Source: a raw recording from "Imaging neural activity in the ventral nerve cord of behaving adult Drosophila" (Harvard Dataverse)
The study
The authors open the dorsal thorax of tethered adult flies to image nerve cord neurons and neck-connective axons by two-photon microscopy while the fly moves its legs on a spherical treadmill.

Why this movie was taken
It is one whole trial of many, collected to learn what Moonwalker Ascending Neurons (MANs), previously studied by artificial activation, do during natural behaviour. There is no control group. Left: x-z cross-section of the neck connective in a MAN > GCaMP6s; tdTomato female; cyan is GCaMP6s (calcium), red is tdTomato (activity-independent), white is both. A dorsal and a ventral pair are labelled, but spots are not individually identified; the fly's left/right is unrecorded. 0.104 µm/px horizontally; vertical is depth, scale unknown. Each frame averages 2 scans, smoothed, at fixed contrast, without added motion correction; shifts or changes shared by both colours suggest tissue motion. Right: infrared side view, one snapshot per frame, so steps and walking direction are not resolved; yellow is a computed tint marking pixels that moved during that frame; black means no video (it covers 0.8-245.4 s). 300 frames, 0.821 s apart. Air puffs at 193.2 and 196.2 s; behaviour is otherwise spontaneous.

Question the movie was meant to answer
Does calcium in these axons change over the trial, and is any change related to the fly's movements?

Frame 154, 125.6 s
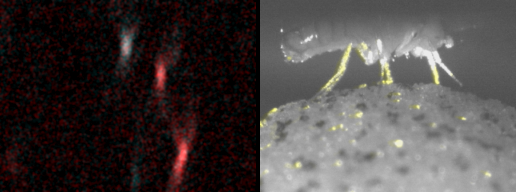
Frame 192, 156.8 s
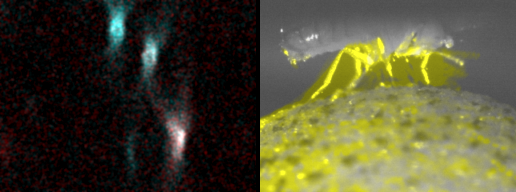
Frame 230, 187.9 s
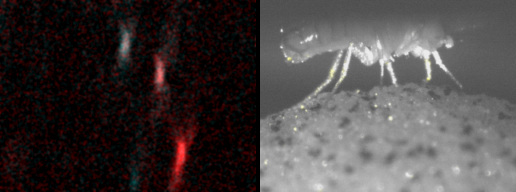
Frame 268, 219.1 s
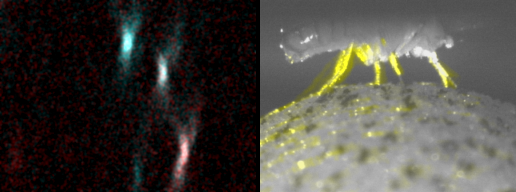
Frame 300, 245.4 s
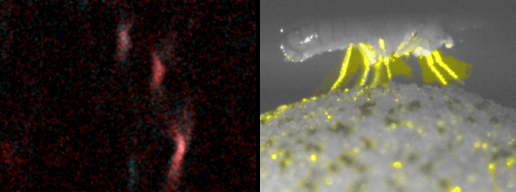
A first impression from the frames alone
During sustained vigorous walking the deepest MAN axon holds high calcium while the shallow pair stays near rest. Seen: at 196.2, 202.7 and 210.1 s the deepest profile is pale (GCaMP6s matching tdTomato) and the neighbouring faint profile is visible, while the second axon is dominated by tdTomato and the shallowest is dim; legs and ball move strongly at 202.7 and 210.1 s. The notes add that the shallow pair had been bright at about 198-199 s and dimmed with walking still in progress, so it was able to respond. The background treats the labelled cells as one population (MANs). Established: neurons sharing a driver line can receive different inputs. Inference: if the shallow two are the dorsal pair and the deep two the ventral pair, the types carry different messages, with the ventral pair following ongoing locomotion and the dorsal pair a more restricted action. Averaging all MAN axons would hide this.

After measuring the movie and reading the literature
A deep nerve-cord axon signals independently of shallow axons
In one of twelve bouts of movement, the deepest labelled axon in a fly's neck kept high calcium while two shallow axons mostly stayed low, and its signal was only loosely tied to theirs over the whole trial, but whether it reports walking is untested.

Moonwalker ascending neurons carry information from the fly's nerve cord to its brain. The driver line labels a dorsal and a ventral pair, and the source paper analysed only the dorsal one. The first reader saw the deepest axon stay bright in a long bout after two air puffs while the shallow axons faded.

What fails or is missing comes first. The pattern occurs in 1 of 12 bouts here, against 2 of 12 reversed. The claim that the deep axon follows ongoing locomotion did not hold: over the trial it tracks movement no better than the dorsal pair, and before this window somewhat less well, 0.68 against 0.78. The window's size is also what unrelated traces would give by chance. Walking direction, axon identity and the effect of puffs cannot be tested with these movies.

The observation itself is real. With calcium signal divided by the red reference, the deep axon rises from 0.13 at rest to about 0.7 and holds, apart from one dip, while the shallow axons have one transient and then fall back towards rest with the ball still moving. A second extraction agrees, and the difference is more than five times the largest between the two shallow axons. Averaging two scans per frame distorts shapes in both colours alike and is unlikely to cause it.

What survives is partial independence. With movement regressed out, the two shallow axons correlate at 0.90-0.97, but deep and shallow at 0.20 (interval -0.08 to 0.47). Leaving the selected window out, it is 0.34, still well below the shallow pair. Both trials of fly 4 show the same order. That makes two of two flies that could be judged. Fly 1 cannot be judged, because dorsal light contaminates its deep regions, and fly 4's registration is imperfect.

When the ball moved and dorsal axons were low, the deep axon was high in 8 of 11 frames here, but that is three episodes, two of them in the selected window. In fly 4 the count is 7 and 13 of 30 frames in one trial and 0 of 14 for both axons in the other. A code for a particular kind of walking is therefore a possibility, not a result. The faint neighbour is no partner of the deep axon and should not be pooled with it.

A later screen, which I opened in passages, reports MANs encoding pushing, backward walking and weakly forward walking, without a dorsal/ventral comparison there. I found no printed deep-axon measurement, but figures were not visible. Ascending neurons with different codes are already known, so interest is moderate. The decisive step is measured ball velocity with per-axon ratios in all five flies, then ventral-only labelling.

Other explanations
1. Two loosely linked signals, with this window picked as the extreme (about 50% as the whole account of the window). For: shift null median equals the observed 0.53, and only 1 of 12 bouts shows it. Against: it still requires that the axons differ.
2. V1 codes turning, direction or another kind of walking (about 30%). For: V1 is low in several moving bouts; V1-V2 in fly4 is only 0.34-0.46. Not testable: ball direction unresolved.
3. Air-puff response or puff-altered walking (about 10-15%). For: the rise starts just after the 193.2 s puff, and this is the only one of 12 bouts with the pattern. Against: V1 reaches similar levels in bouts without puffs (129-133, 140-147, 181-194), though dorsal is high there too, and it stays high >10 s after the last puff. A puff effect on the dorsal side, or on behaviour, is not excluded.
4. Motion, focus or averaging artefact (about 4% for the window). Against: red-normalised, two ROI methods, shallow-pair difference at most 0.09.
5. Dorsal glow onto deep spots: real in fly 1, where axon-free gaps correlate 0.71-0.84 with dorsal. It creates false similarity, not this difference, but may inflate deep-dorsal coupling elsewhere.
6. The deep spot is another neuron, not a ventral MAN (about 20%). For: spots unidentified; Vx is GCaMP-rich and not V1's partner. Against: the line is described as labelling two pairs, and fly4 shows two deep spots.

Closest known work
Nearest: PMC6197219 (opened in passages), same line, preparation and data. Same: dorsal pair tightly coupled; pairs treated as different. Left as new: a measured deep-axon signal, its weak coupling to the dorsal pair, and cases in both directions (2 flies, 3 trials).
PMC10076225 (Chen et al. 2023, opened in passages): screen of 247 ascending-neuron ROIs including this MAN line. MANs encode pushing and backward walking prominently and forward walking weakly (Extended Data Fig. 7a); other ascending neurons encode walking or turning. Same: ascending axons encode behavioural states, with left-right differences in some. Differs: passages found treat MANs together; extended figures not visible and might show separate ROIs.
PMC12222017 (search result only): connectome of ascending and descending neurons, not checked for MAN types.
PMC7710706 (search result only): targets of moonwalker descending neurons.

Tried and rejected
- 'Deep axon follows locomotion better than dorsal': rejected as a rule.
- Extremity of the window as evidence: rejected; shift null median equals the observed 0.53.
- Bout-level V1-D correlation of 0.02 (12 bouts): too few bouts to be precise, so not used as the main evidence. It is 0.38 and -0.34 for V1 in fly4's two trials.
- Tint maps for a leg signature: dorsal and deep nearly the same, so behaviour type not separated.
- V1 and Vx as one pair: r = 0.44, 0.19 with the other ROI. Vx is at the image edge, so 'deep two' is not supported.
- Fly 1 as a counterexample (deep-dorsal r = 0.90) or as support: neither; gaps show the same coupling, and tight deep ROIs track movement within the null (0.19 and 0.18).
- Fly4 registration: shifts hit their limit in some frames throughout both trials and in most late frames of 1613. A check limits 1613 to frames 10-230; checks do not. Residual misalignment can lower coupling, although D1-D2 stays 0.98.
- Averaging or excerpting: each frame averages two scans, which doubles profiles during motion but affects both colours alike; D1-D2 noise benchmark is small. The x-z view is a section, not a projection, but depth blur mixes neighbours (fly 1). The movie is a whole trial; the selected excerpt is frames 237-260.
- Local 5-95% scaling exaggerates small ranges, so raw ratios are given.
- Ball tint gives amount of image motion, not speed or direction.

